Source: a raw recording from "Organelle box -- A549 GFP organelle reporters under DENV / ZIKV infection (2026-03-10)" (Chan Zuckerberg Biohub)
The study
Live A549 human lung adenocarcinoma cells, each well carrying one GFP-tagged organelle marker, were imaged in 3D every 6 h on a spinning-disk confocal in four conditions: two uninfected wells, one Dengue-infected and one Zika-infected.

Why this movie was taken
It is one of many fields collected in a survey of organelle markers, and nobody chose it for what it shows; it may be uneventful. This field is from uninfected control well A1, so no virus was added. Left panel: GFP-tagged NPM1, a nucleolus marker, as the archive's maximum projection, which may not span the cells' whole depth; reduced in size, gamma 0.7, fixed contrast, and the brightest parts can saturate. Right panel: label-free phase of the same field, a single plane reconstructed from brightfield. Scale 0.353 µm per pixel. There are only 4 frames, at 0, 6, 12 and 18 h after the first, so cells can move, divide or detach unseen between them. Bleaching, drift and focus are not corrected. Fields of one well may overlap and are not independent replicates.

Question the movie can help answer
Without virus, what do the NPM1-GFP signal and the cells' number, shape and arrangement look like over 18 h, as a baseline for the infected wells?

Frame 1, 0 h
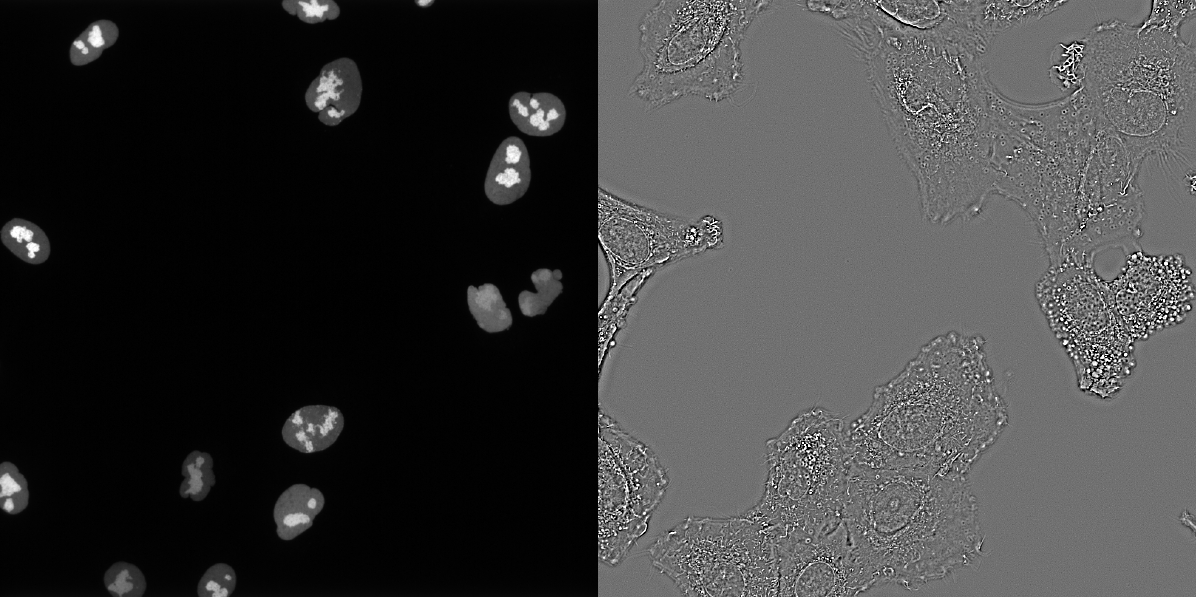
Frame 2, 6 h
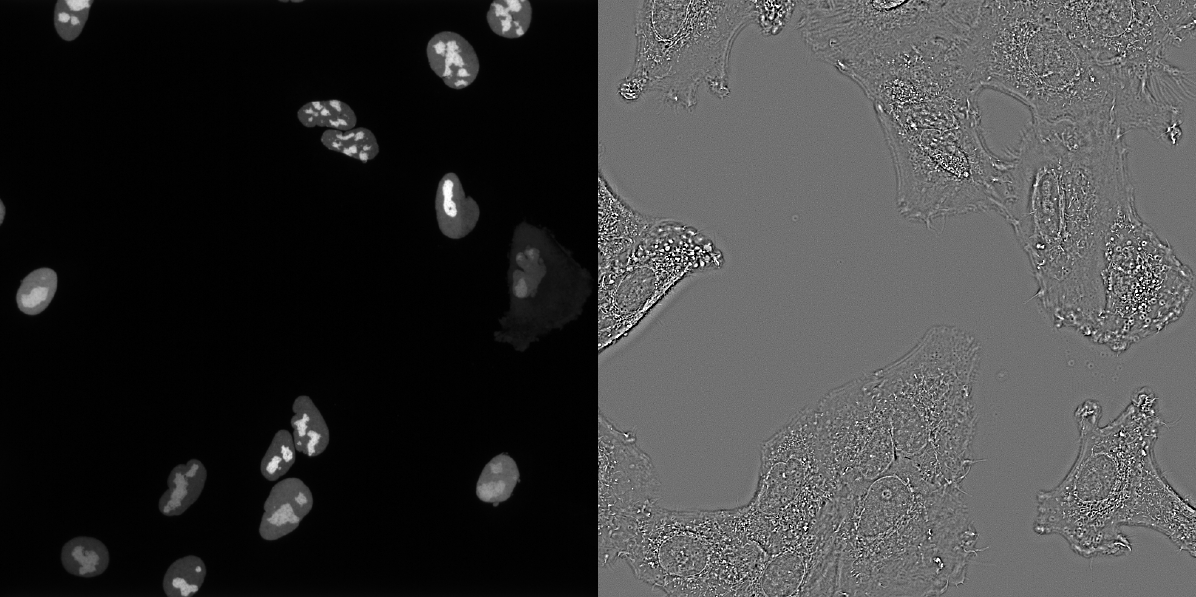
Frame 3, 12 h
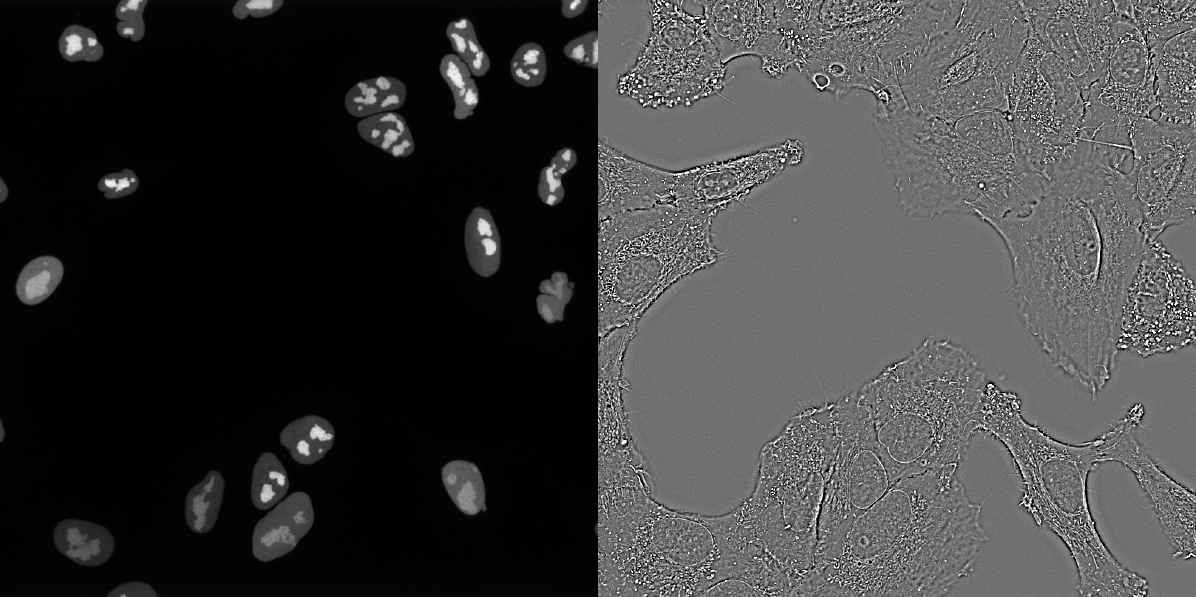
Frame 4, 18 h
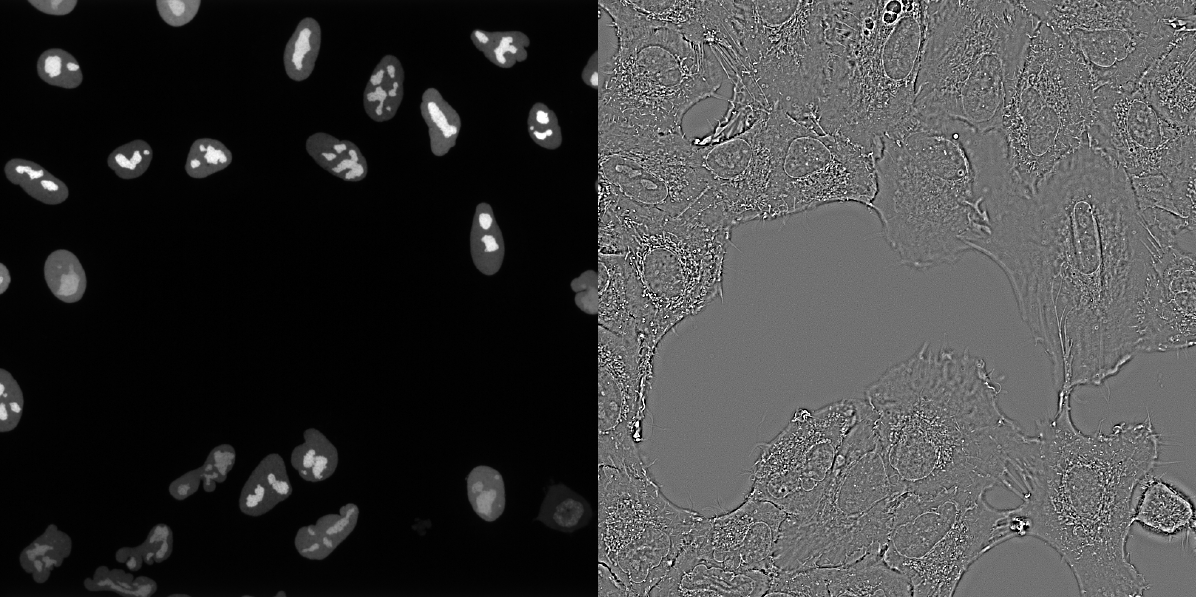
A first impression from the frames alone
Deeply lobed nucleus loses part of its NPM1 to the whole cytoplasm, then regains it and survives. The frames show an indented, blebbed nucleus with almost even NPM1 at 0 h. At 6 h the nucleus is dimmer but still sharply outlined, and NPM1 fills the spread cytoplasm. At 12 h the cytoplasm is largely clear and the nucleus is still lobed. A similar lobed nucleus remains at the edge at 18 h. Envelope ruptures in other cancer cells usually seal within about an hour, so a 6 h frame would catch a single one only by luck. This raises the possibility of repeated or prolonged leakage (inference). Failed mitosis is less likely because the nucleus was already lobed and kept its outline. NPM1 is also scarcely condensed before the leak, so weak nucleoli may come first rather than follow from it.

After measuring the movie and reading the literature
A lobed nucleus leaks, then refills
In one uninfected lung cancer cell with a lobed nucleus, about half of a tagged nuclear protein was missing from the nucleus and present in the cytoplasm at one time point, and back six hours later; a brief tear of the nuclear envelope, a known event, is the likeliest but untested cause.

One cell, in one of six movies, shows this event. The tests that would name its cause (an NLS reporter, BAF, cGAS or lamin, labelled DNA, minute-scale imaging) cannot be run here. Two checks came out against: nuclear outlines do not identify the cell better than chance, and its nuclear/cytoplasmic ratio falls within that of early-G1-like cells.

What is seen: a granular cell at the lower right of the upper island has a C-shaped, blebbed nucleus at 0 h with NPM1-GFP confined to it. At 6 h a similarly lobed nucleus is dimmer and GFP fills the spread cell. At 12 h the nucleus is bright and the cytoplasm dark. Nuclear NPM1 goes 260, 140, 269, while cytoplasm rises about 30-fold and falls back. Its ring-to-nucleus ratio at 6 h is the highest of 333 nuclei. Neighbours are unaffected, so bleaching, focus and display do not explain it. Maximum projection may distort the balance, which is 17% too high at 6 h, but hardly creates a filled cytoplasm.

Identity rests on position, phase texture and lobe layout. At 18 h the nucleus is cut by the edge and is only probably the same.

Best explanation, inferred, about 65%: a transient envelope rupture in a misshapen nucleus, with resealing. The main rival is division (about 20%). For it: nuclear signal near half, a smaller nucleus, a ratio of 5.0, and a cell reaching the field edge, where a sister could hide. Against it: lobes before and after, no filled sister in view, full nuclear content at 12 h, and a smoother texture than four early-G1-like nuclei (0.178 against 0.244-0.429); the number of foci does not discriminate. Regulated export without rupture (about 10%) is untested. Nucleolar contrast rises slightly at 6 h, but the foci dim too, so it helps little.

The reader's extensions fare less well. One positive frame cannot show repeated or prolonged leakage. Weak nucleoli do precede the leak here, but other weakly contrasted nuclei have dark surroundings.

0 of 5 other movies show an equally strong reversible leak; 2 of 5, both well B1, have faint last-frame hazes.

The record has no paper. The nearest opened paper, PMC5527285, reports leaks averaging 15 min in misshapen cancer nuclei after myosin-phosphatase loss, which also ruptures A549 nuclei; blebs preceding repeated ruptures are in PMC13761373. What is left as new is a single probable example with NPM1-GFP in an untreated A549 cell. Its use is a caution: cytoplasmic NPM1 occurs in these uninfected wells, clearly with division and in this cell probably by rupture.

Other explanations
1) Mitosis, failed mitosis or slippage between 0 and 6 h, with incomplete re-import in early G1 (about 20%). For: nuclear total near half, smaller nucleus, ratio inside the range of early-G1-like cells (about 4.9-8.9, the top value contaminated by neighbours). Against: lobes and cleft before and after; no filled sister in view, though one could be past the edge; whole-cell mask total not halved and nuclear total fully back at 12 h; fine-texture score 0.178 against 0.244-0.429 in only four early-G1-like nuclei, one of them from the Zika well. Number of foci does not discriminate: 3 here, 1-5 in those four.
2) Regulated export, stress shuttling or a nuclear-pore defect without rupture (about 10%). For: NPM1 shuttles (abstract). Against: one cell only. Not testable without a second reporter.
3) Different cells at different times (about 4%). For: outline overlap not better than unrelated nuclei. Against: position, phase granularity, lobe layout.
4) Projection, bleaching, focus or contrast artefact (about 1%): neighbours in the same frames are unaffected. The maximum projection could distort the size of the nuclear fall, but hardly create cytoplasm filled to the cell edge. Excerpting and 6 h spacing hide onset, duration and any unseen division.

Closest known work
NEAREST: PMC5527285 (opened at passages). Myosin-phosphatase loss makes cancer nuclei dysmorphic and rupture-prone, including A549; leaks averaged 15 min, with 0 events in 83 control cells over 4 h. Same: misshapen nucleus, leak, recovery. Differs: induced by depletion, NLS/NES reporters. Left as new: only that NPM1-GFP shows what looks like such an event in an untreated A549 cell (n = 1).
PMC13761373 (opened at passages): blebs usually come first, rupture repeatedly (2.2 per bleb in one MEF set), repair in about 10 min. Differs: MEF/HT1080, NLS-GFP.
PMC12669966 (opened at passages): NLS-GFP spills and returns in about 10 min; no A549 passage found.
PMC10933478 (opened at passages): large proteins lacking sorting signals stay misplaced for hours. Differs: U2OS, engineered reporter; NPM1 has targeting signals (established knowledge).
PMC4962089 (opened at passages): spontaneous ruptures in lamin A/C-deficient MEFs.
PMC10329659 (opened at passages): A549 under Transwell envelope stress; no spontaneous NPM1 leak in the passages.
PMC4032110 (abstract only): NPM1/B23 on mitotic chromosomes.

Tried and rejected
Outline overlap as proof of identity: rejected, unrelated nuclei score as high. Nuclear/cytoplasmic ratio as proof of rupture: rejected, early-G1-like cells overlap. Number of foci against early G1: rejected, overlaps. Exact mass balance: not met, 17% up at 6 h. Weak nucleoli as predictor: rejected as non-specific. Automatic halos along the bottom edge (y about 590) are a dim edge band, and some high rings (u1_7 frames 3-4, bottom left) are neighbouring nuclei; not counted. Persistently diffuse cells in uninfected2_0 are another phenotype. No fifth-well or denser data were available to test for a sister outside the field.

